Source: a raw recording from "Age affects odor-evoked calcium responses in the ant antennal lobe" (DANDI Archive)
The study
The authors ask whether odour coding in the antennal lobe differs between young, nurse-like clonal raider ants (Ooceraea biroi, about two weeks old) and older, forager-like ants (about two months). Ants received five general odorants, two alarm pheromones or paraffin oil solvent; odorants were at 3% or 48%.

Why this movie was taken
It is one trial of that collection, not chosen for what it shows. A living 61-day-old worker received 3% isopropanol, a general odorant, triggered from 2.4 to 7.4 s. GCaMP6s reports calcium in Orco-positive olfactory sensory axons in the glomeruli (line also carries ie1-DsRed). Two-photon imaging, right antennal lobe; up is lateral, right anterior, though the picture may be rotated or mirrored. Top row: mean of 4 planes 25-70 µm deep; bottom: 4 planes 85-130 µm deep. Left: fluorescence; right: dF/F against the first 3 volumes (dark grey none, brighter a rise, darker a fall). 40 volumes, 1.21 s apart, 0 to 47.18 s; 0.385 µm pixels. Only 8 of 33 planes are used, so some glomeruli are missed. Planes are aligned in x and y only; depth shifts can cause flicker or mottling, and bleaching slow dimming.

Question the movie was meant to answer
Does calcium in the glomeruli change around the odour, and if so where, when and in which direction?

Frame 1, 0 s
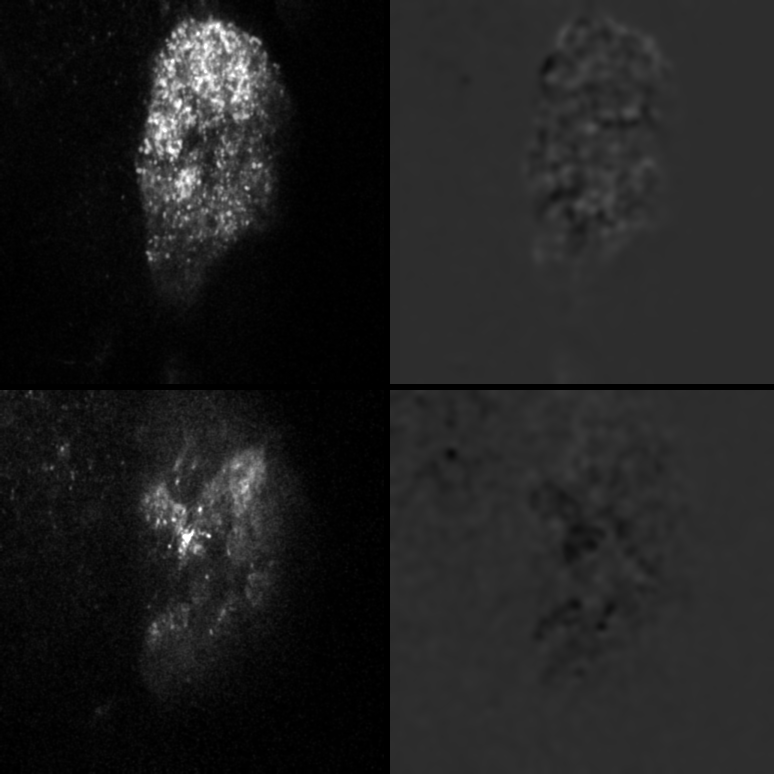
The Orco-positive sensory axons of this ant's right antenna are at or near rest, about 2.4 s before isopropanol is triggered. Their cell bodies lie in the antenna. Each neuron typically expresses one odorant receptor together with the co-receptor Orco, and in insects generally, axons sharing a receptor converge on the same glomerulus. Odorants open receptor-Orco channels, spikes travel to the axon terminals, and calcium enters there to release transmitter onto projection neurons and local interneurons. GCaMP6s in the axons reports that presynaptic calcium, so this is the input to the lobe rather than its processed output. Clonal raider ants have roughly 500 glomeruli, and the trial asks which of those sampled 3% isopropanol recruits in an older, forager-age worker.

Resting GCaMP6s fluorescence shows densely packed, punctate axonal neuropil in the shallower planes, and sparser, patchy innervation deeper, probably a mix of glomeruli and axon bundles. This brightness reflects indicator amount and axon density as well as calcium, so bright patches are not necessarily active. dF/F is close to zero, with fine mottling in the shallow planes and a few slightly darker central patches in the deep ones. Since this volume is part of its own baseline, and small depth shifts could produce such texture, I see no convincing glomerular activity yet.

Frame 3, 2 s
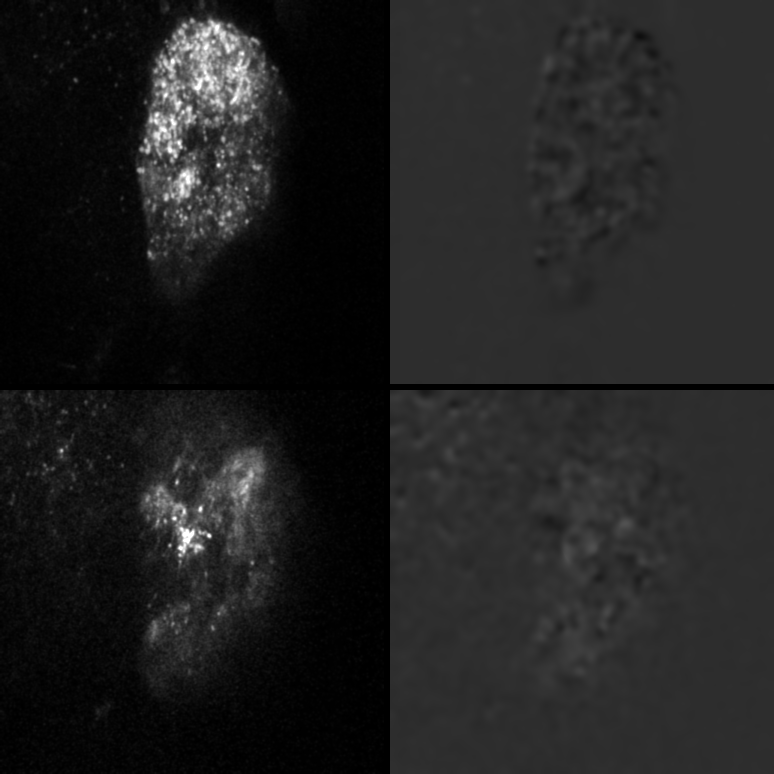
The sensory axons still show no odour response, and the valve is only just being triggered as this volume is acquired. Isopropanol must still travel to the antenna, enter the sensilla and open receptor-Orco channels before spikes can carry the signal to the lobe, so this volume probably captures the terminals' resting calcium.

In the deep planes, the central patches that were slightly dark at 0 s are now marginally brighter than baseline, while the shallow neuropil is finely mottled and very slightly darker overall. Because these three volumes define the baseline, their deviations must roughly cancel, so a dip in the first forces a rise in the others. The faint deep brightening therefore need not mean calcium entry. It is no larger than the volume-to-volume flicker and does not fill a glomerulus-shaped territory; small depth shifts or weak spontaneous firing could explain it. This scatter sets the level that a real glomerular response must exceed.

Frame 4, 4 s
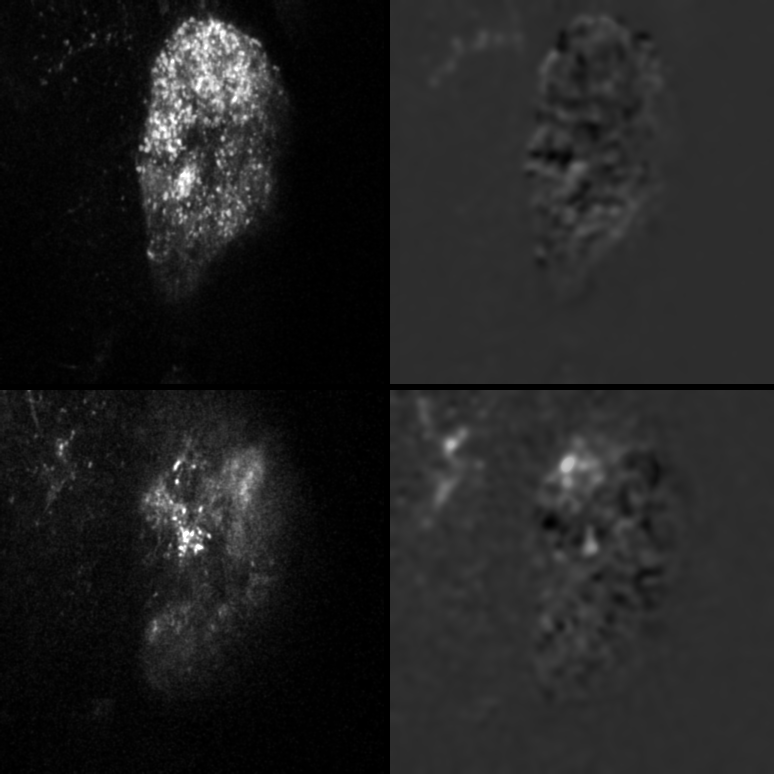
The tissue has shifted just as isopropanol could be reaching the antenna, so a sensory response cannot yet be separated from movement. In the deep planes, GCaMP6s signal rises by about 70% in a compact lateral patch with a fainter halo, and more weakly in a smaller central spot. Calcium entry into the terminals of one or a few receptor-defined axon groups would fit that timing, about a second after the trigger. The rise is centred on a small arc of puncta already visible at rest, which nearly doubles in raw brightness without moving sideways, as calcium in labelled axons could do.

However, thread-like structures posterior to the lobe, outside its glomeruli, brighten in the same volume at both depths, and the deep ones slide laterally by about 1 µm relative to the lobe. Patches near the deep puncta and a posterior part of the shallow lobe darken. Such mixed rises and falls suggest tissue moving through the sampled planes, perhaps because the ant moved, either spontaneously or in reaction to the stimulus. The lateral patch remains a candidate: calcium should keep it raised during the odour, whereas a brief shift should reverse everywhere together.

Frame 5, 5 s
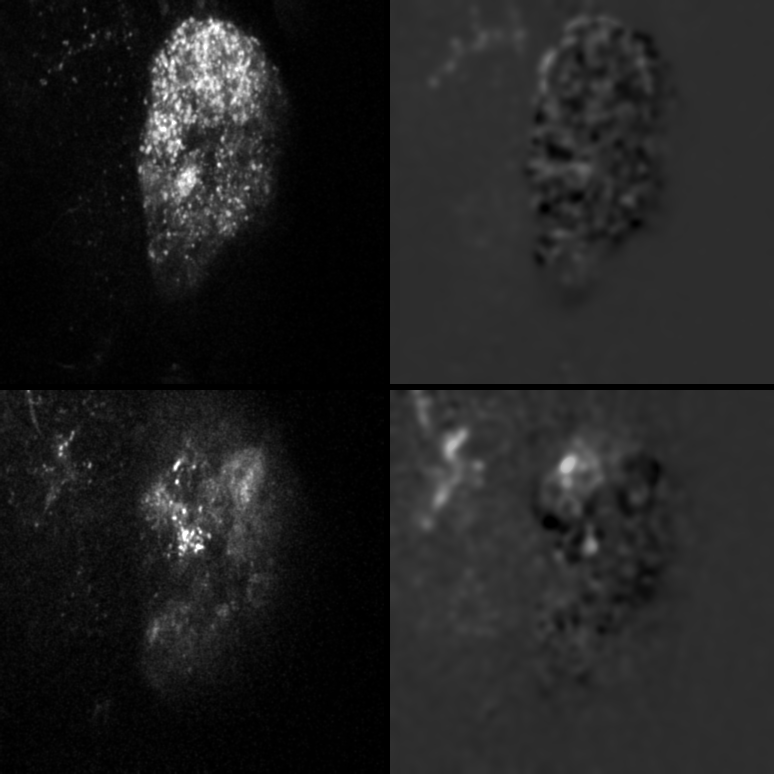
The lobe now looks displaced in depth and still moving slightly, so the deep lateral signal cannot yet be credited to isopropanol, although the odour is still being delivered. The compact lateral patch and the small central spot stay raised in the same places, as sustained calcium entry into a few axon terminals would predict. But the threads posterior to the lobe have also brightened further and show over more of their length, and the dark spot beside the lateral patch persists.

Deep neuropil farther anterior has darkened, partly as a ring around a less changed centre, and the shallow lobe shows more dark mottling inside a faintly brighter lateral rim. Such edge-like changes probably come from glomerular borders shifting through the planes; inhibition of many axon groups is possible but would not explain the threads. My earlier test was too simple: a lasting shift would persist too, so a fall locked to odour offset, with the threads unchanged, would be stronger evidence.

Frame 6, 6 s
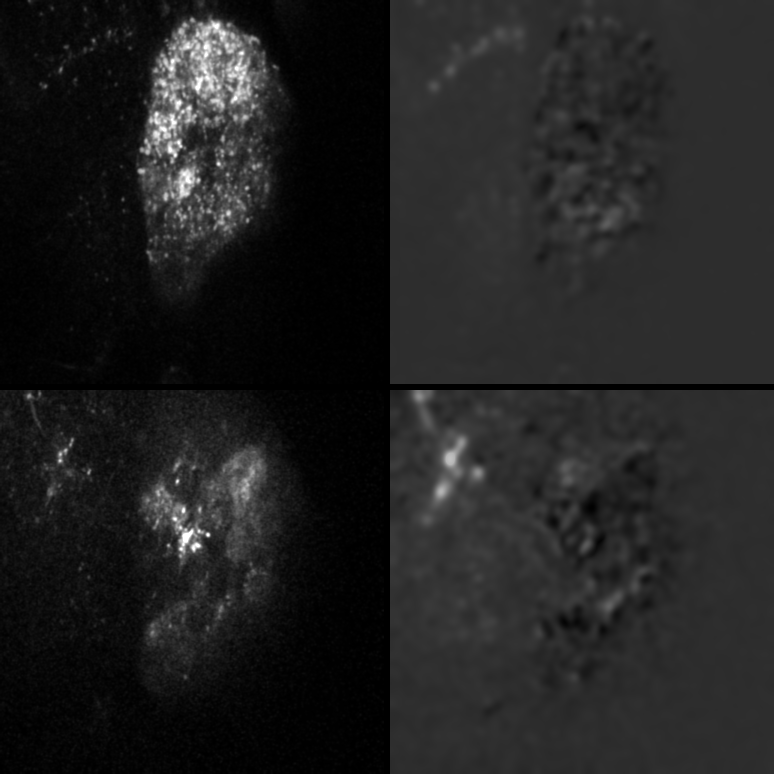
The candidate deep lateral response has collapsed while isopropanol is still being triggered, so sustained calcium entry into those terminals now looks unlikely. Within one volume the compact patch falls from about 75% to below 20% above baseline, the central spot dims, and the dark spot beside the patch and the ring of darkening farther anterior largely disappear. In the same step the tissue outside the lobe slides back medially by more than 1 µm. Rises, falls and position changing together suggest tissue moving through the imaging planes. Rapid adaptation of a few axon groups, followed by indicator decay, could end a rise this quickly, but would not readily erase the neighbouring darkening or move the threads.

The tissue has not simply returned to its starting position. The threads posterior to the lobe brighten slightly further at depth and look more beaded there, while a new oblique bright streak lies beside fresh dark patches in the deep medial neuropil, where the raw signal shows a sharper dark gap. A new depth or tilt probably explains this best. The shallow axons show weaker mottling, again without a convincing odour response.

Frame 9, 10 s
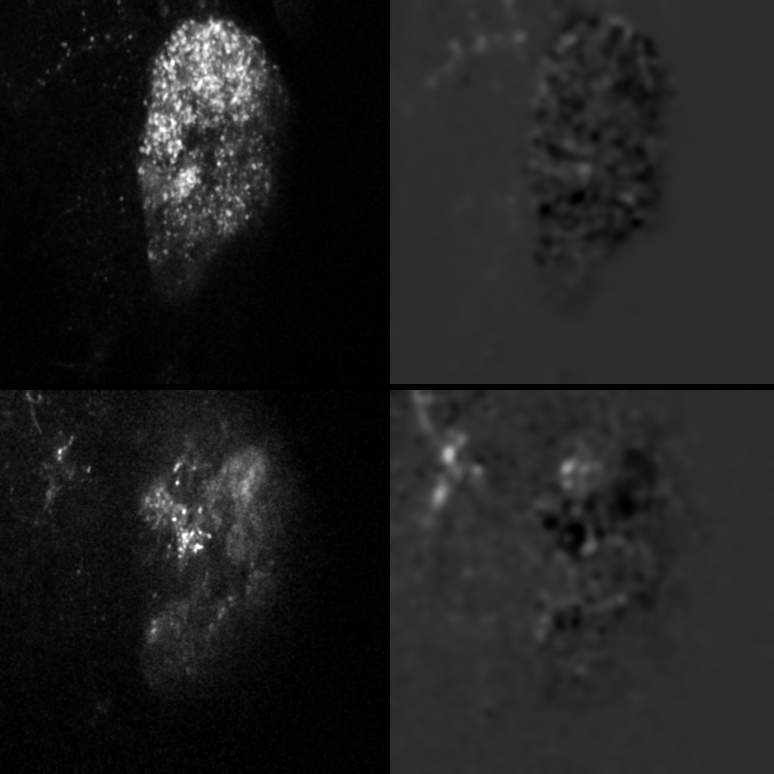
The deep lateral patch brightens again just as the isopropanol trigger ends, which is the wrong timing for a simple odour-on response in these axon terminals. It stays faint through about 7 s, then gains beaded bright points by 8 s and is brighter at 10 s. Lingering odour or a burst of firing at odour offset could raise presynaptic calcium this late.

However, the neuropil just medial to it and a smoother, roughly glomerulus-sized territory anterior to it darken over the same interval, much as the rise and falls at 4-5 s came and went together. A partial return to that earlier depth or tilt is the simpler explanation. Suppressed firing or presynaptic inhibition in the anterior territory remains possible but is not shown. The threads posterior to the lobe stay bright after the trigger ends, so some displacement persists. The shallow axons look darker overall and mottled, probably from movement with some bleaching, without a convincing glomerular rise.

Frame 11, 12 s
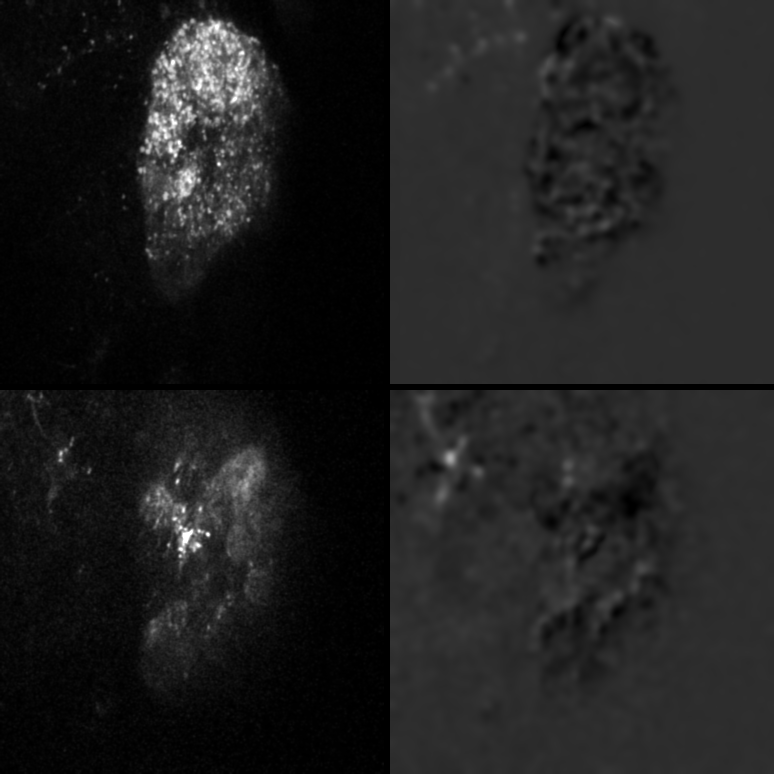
The deep lateral axons do not hold the calcium rise that seemed to return at 10 s, so a lingering or odour-offset response is now unlikely. By 11 s the patch is gone, together with the dark spots medial to it, and at 12 s only two faint puncta reappear. GCaMP6s usually decays more gradually, and calcium clearance would not erase neighbouring darkening, so tissue moving through the planes again fits better.

The anterolateral deep territory behaves differently: it stays darker than baseline at 11 s, when most other changes fade, and is slightly darker at 12 s. Reduced firing or presynaptic inhibition could lower calcium there for seconds, but so could a lasting tilt or bleaching. The threads outside the lobe remain bright, though somewhat weaker, and paired bright and dark edges line the medial deep neuropil, so displacement persists. The shallow axons smooth out at 11 s, then become mottled again, without a glomerular rise.

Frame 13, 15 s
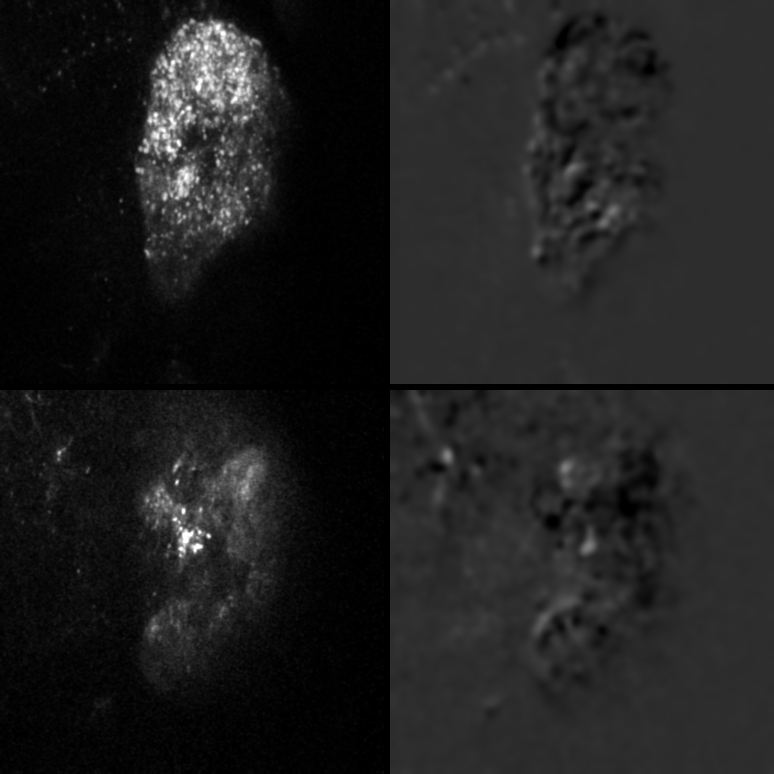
The deep lobe has probably swung back to an earlier depth, because the lateral patch returns for a third time, about 6 s after the isopropanol trigger ended. At 13 s its two puncta brighten within a faint rounded halo, together with the small central spot, while the dark spot posteromedial to the patch reappears. The same rises and falls came together at 4-5 s, and all persist, slightly weaker in the patch, at 15 s. Repeated spontaneous bursts could raise calcium in one axon group, but would not explain the linked darkening. Body or gut movements shifting the brain are a plausible cause, not one seen here.

The anterolateral territory stays dark through both states, and darkening now extends medially along the anterior margin. Lasting presynaptic inhibition remains possible, but this spread along an edge favours tilt, perhaps with bleaching. The threads outside the lobe are fading, as if displacement is partly relaxing. The shallow axons show paired bright and dark edges medially, without a convincing glomerular response.

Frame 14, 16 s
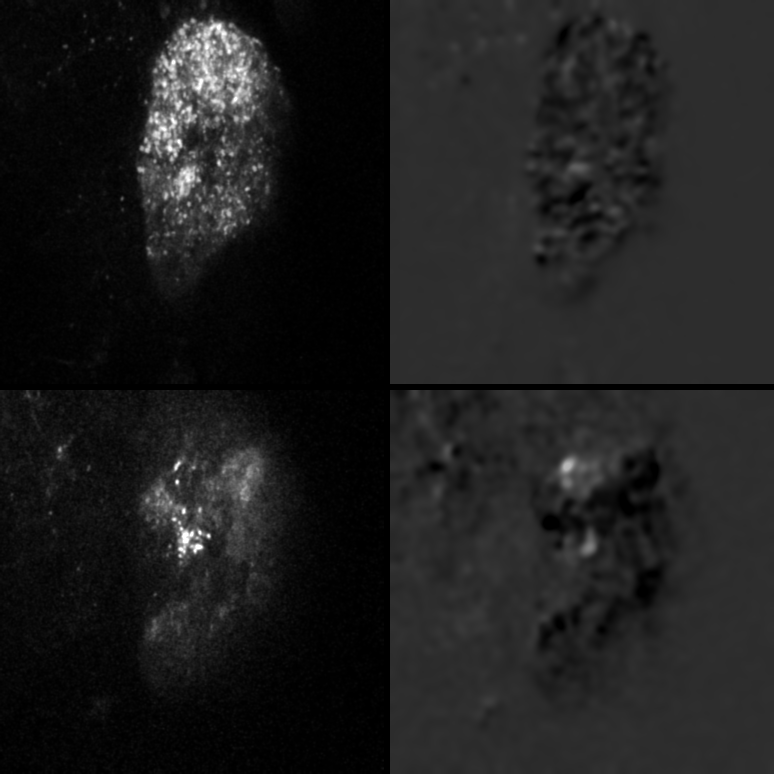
The deep lobe probably shifts again about 9 s after the isopropanol trigger ended, so the stronger lateral signal is still not a convincing odour response. Within one volume the lateral patch brightens, mainly at one beaded punctum with a patchy halo, and the central spot strengthens slightly. The dark spot posteromedial to the patch enlarges, the anterolateral territory deepens, and darkening extends along the anterior margin into the medial neuropil, where the oblique bright streak disappears. A spontaneous burst in a few axons could lift the patch, but would not readily explain these linked changes.

The threads posterior to the lobe fade at both depths even as the patch brightens, so displacement is not simply relaxing, as I suggested at 15 s; a different depth or tilt fits better. Broad presynaptic inhibition could contribute to the darkening, but its irregular, edge-like pattern favours movement, perhaps with bleaching. The shallow axons lose most of their medial brightening and look slightly darker, without a glomerular rise.

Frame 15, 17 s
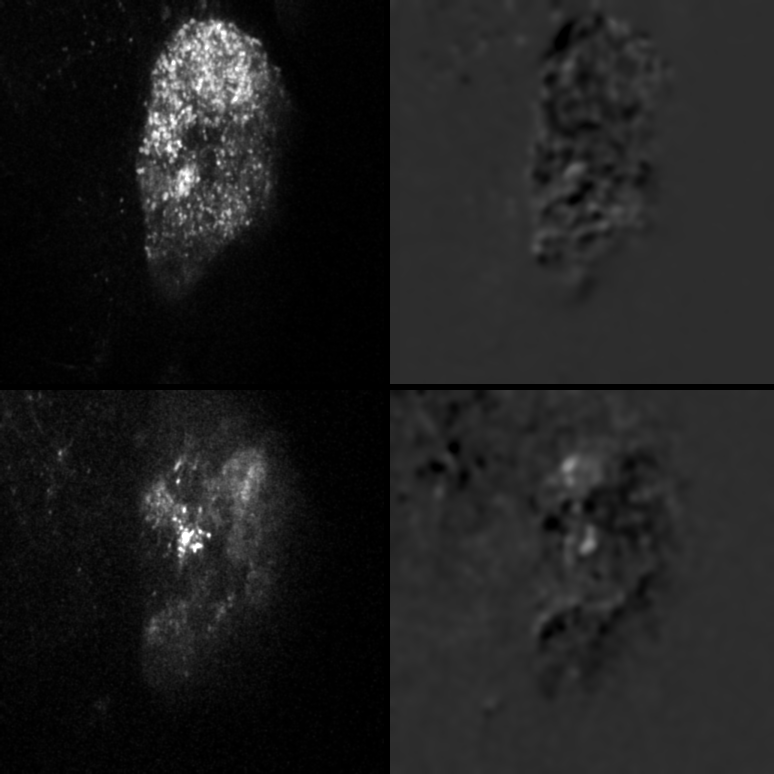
The deep lobe is probably still shifting, now about 10 s after the isopropanol trigger ended, and the anterolateral territory no longer looks like lasting inhibition. Its darkening weakens sharply within one volume, as does that along the anterior margin. Bleached GCaMP6s would not recover so quickly, so bleaching alone cannot have caused that deepening; axon terminals regaining calcium could brighten this fast, but the lateral patch dims in the same step, which again links rise and fall.

Along the medial deep neuropil, scattered darkening sharpens into a thin bright rim beside a dark one, as expected if a tissue border moved slightly. Around the threads posterior to the lobe, dark spots now outnumber bright ones, so that tissue has passed beyond its starting position rather than settling back. The central spot stays raised, perhaps from a few active axons or a bright structure held in the planes. The shallow axons darken at their posterolateral edge and lighten anteriorly, without a glomerular rise.

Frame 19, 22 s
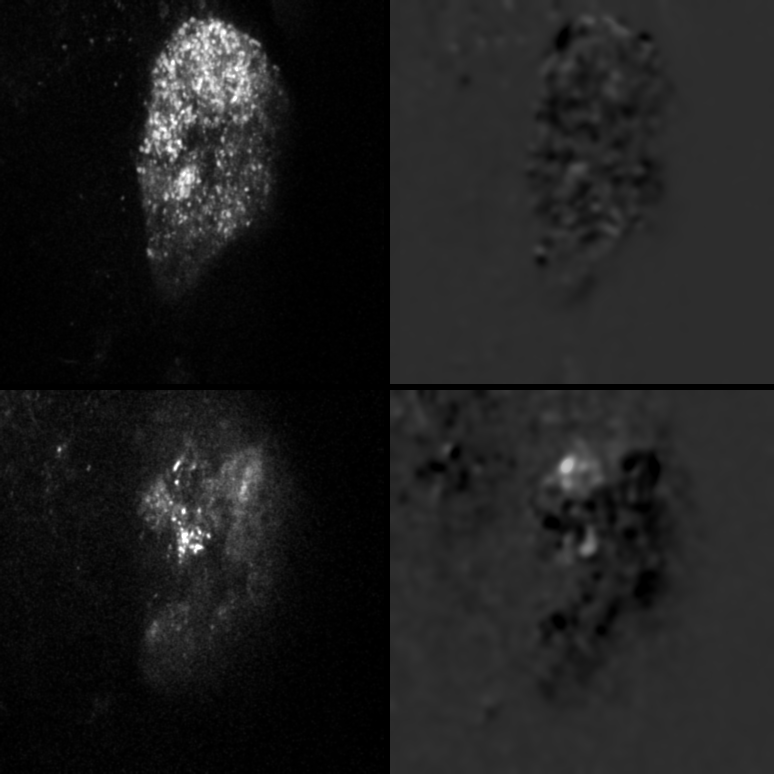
The deep lobe probably moves back to the state seen at 16 s, because the lateral patch and its surrounding darkening return together about 15 s after the isopropanol trigger ended. The patch fades by 18 s and stays faint through 21 s, then brightens within one volume at 22 s, again mainly at one punctum with a patchy halo. In that same step the anterolateral territory and anterior margin darken strongly, and the medial bright rims, strongest at 18 s, give way to dark spots.

A spontaneous burst in one axon group that drives presynaptic inhibition of its neighbours could produce this pairing, but the bright-dark borders fit movement better. The similar states near 4-5, 10, 16 and 22 s hint at a slow, irregular body or gut rhythm, though this is a guess.

The central spot stays raised through these states, which favours a lasting displacement over firing. Tissue around the posterior threads stays mostly dark, so it has not returned to its starting position. The shallow axons flicker without a glomerular response.

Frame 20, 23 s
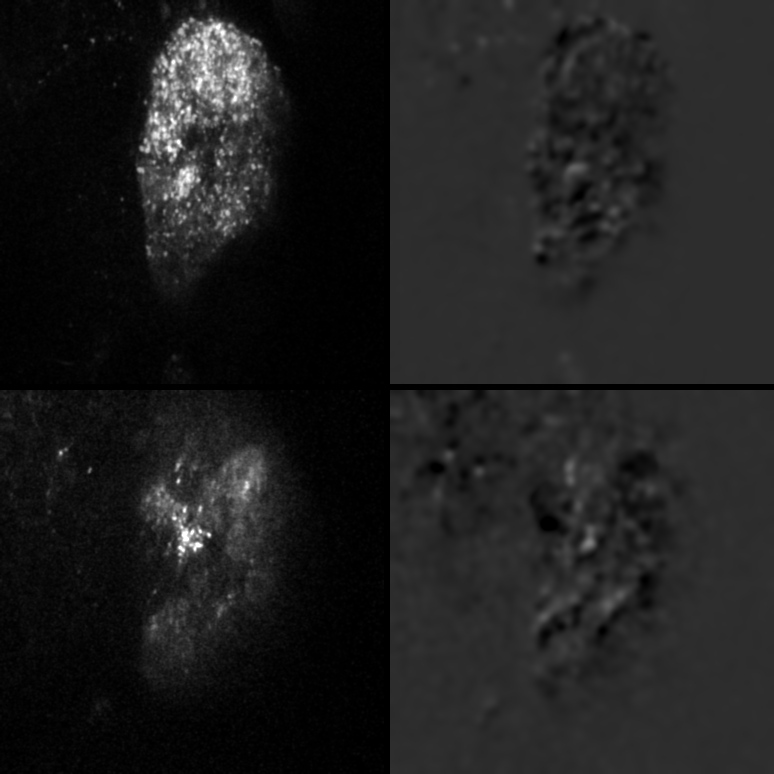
The deep lobe probably swings out of the 22 s position within one volume, now about 16 s after the isopropanol trigger ended, rather than its axons ending a burst. The lateral patch collapses to a faint streak in 1.2 s, and the dark spots between it and the central spot mostly clear with it. GCaMP6s decay after a short burst could account for much of the patch's fall, and axons it had been inhibiting could regain calcium. Neither would explain why the tissue outside the lobe slides back medially by about 1 µm in the same step, or the changes at the medial edges.

There, two oblique bright rims return, each with a dark rim on its medial side. This shared polarity suggests that the local neuropil slid or tilted laterally as a piece. The spot at the posterior edge deepens, while the anterolateral territory stays dark but less so. The central spot remains raised, and the posterior threads mix bright and dark points. The shallow axons show stronger medial mottling, without a glomerular response.

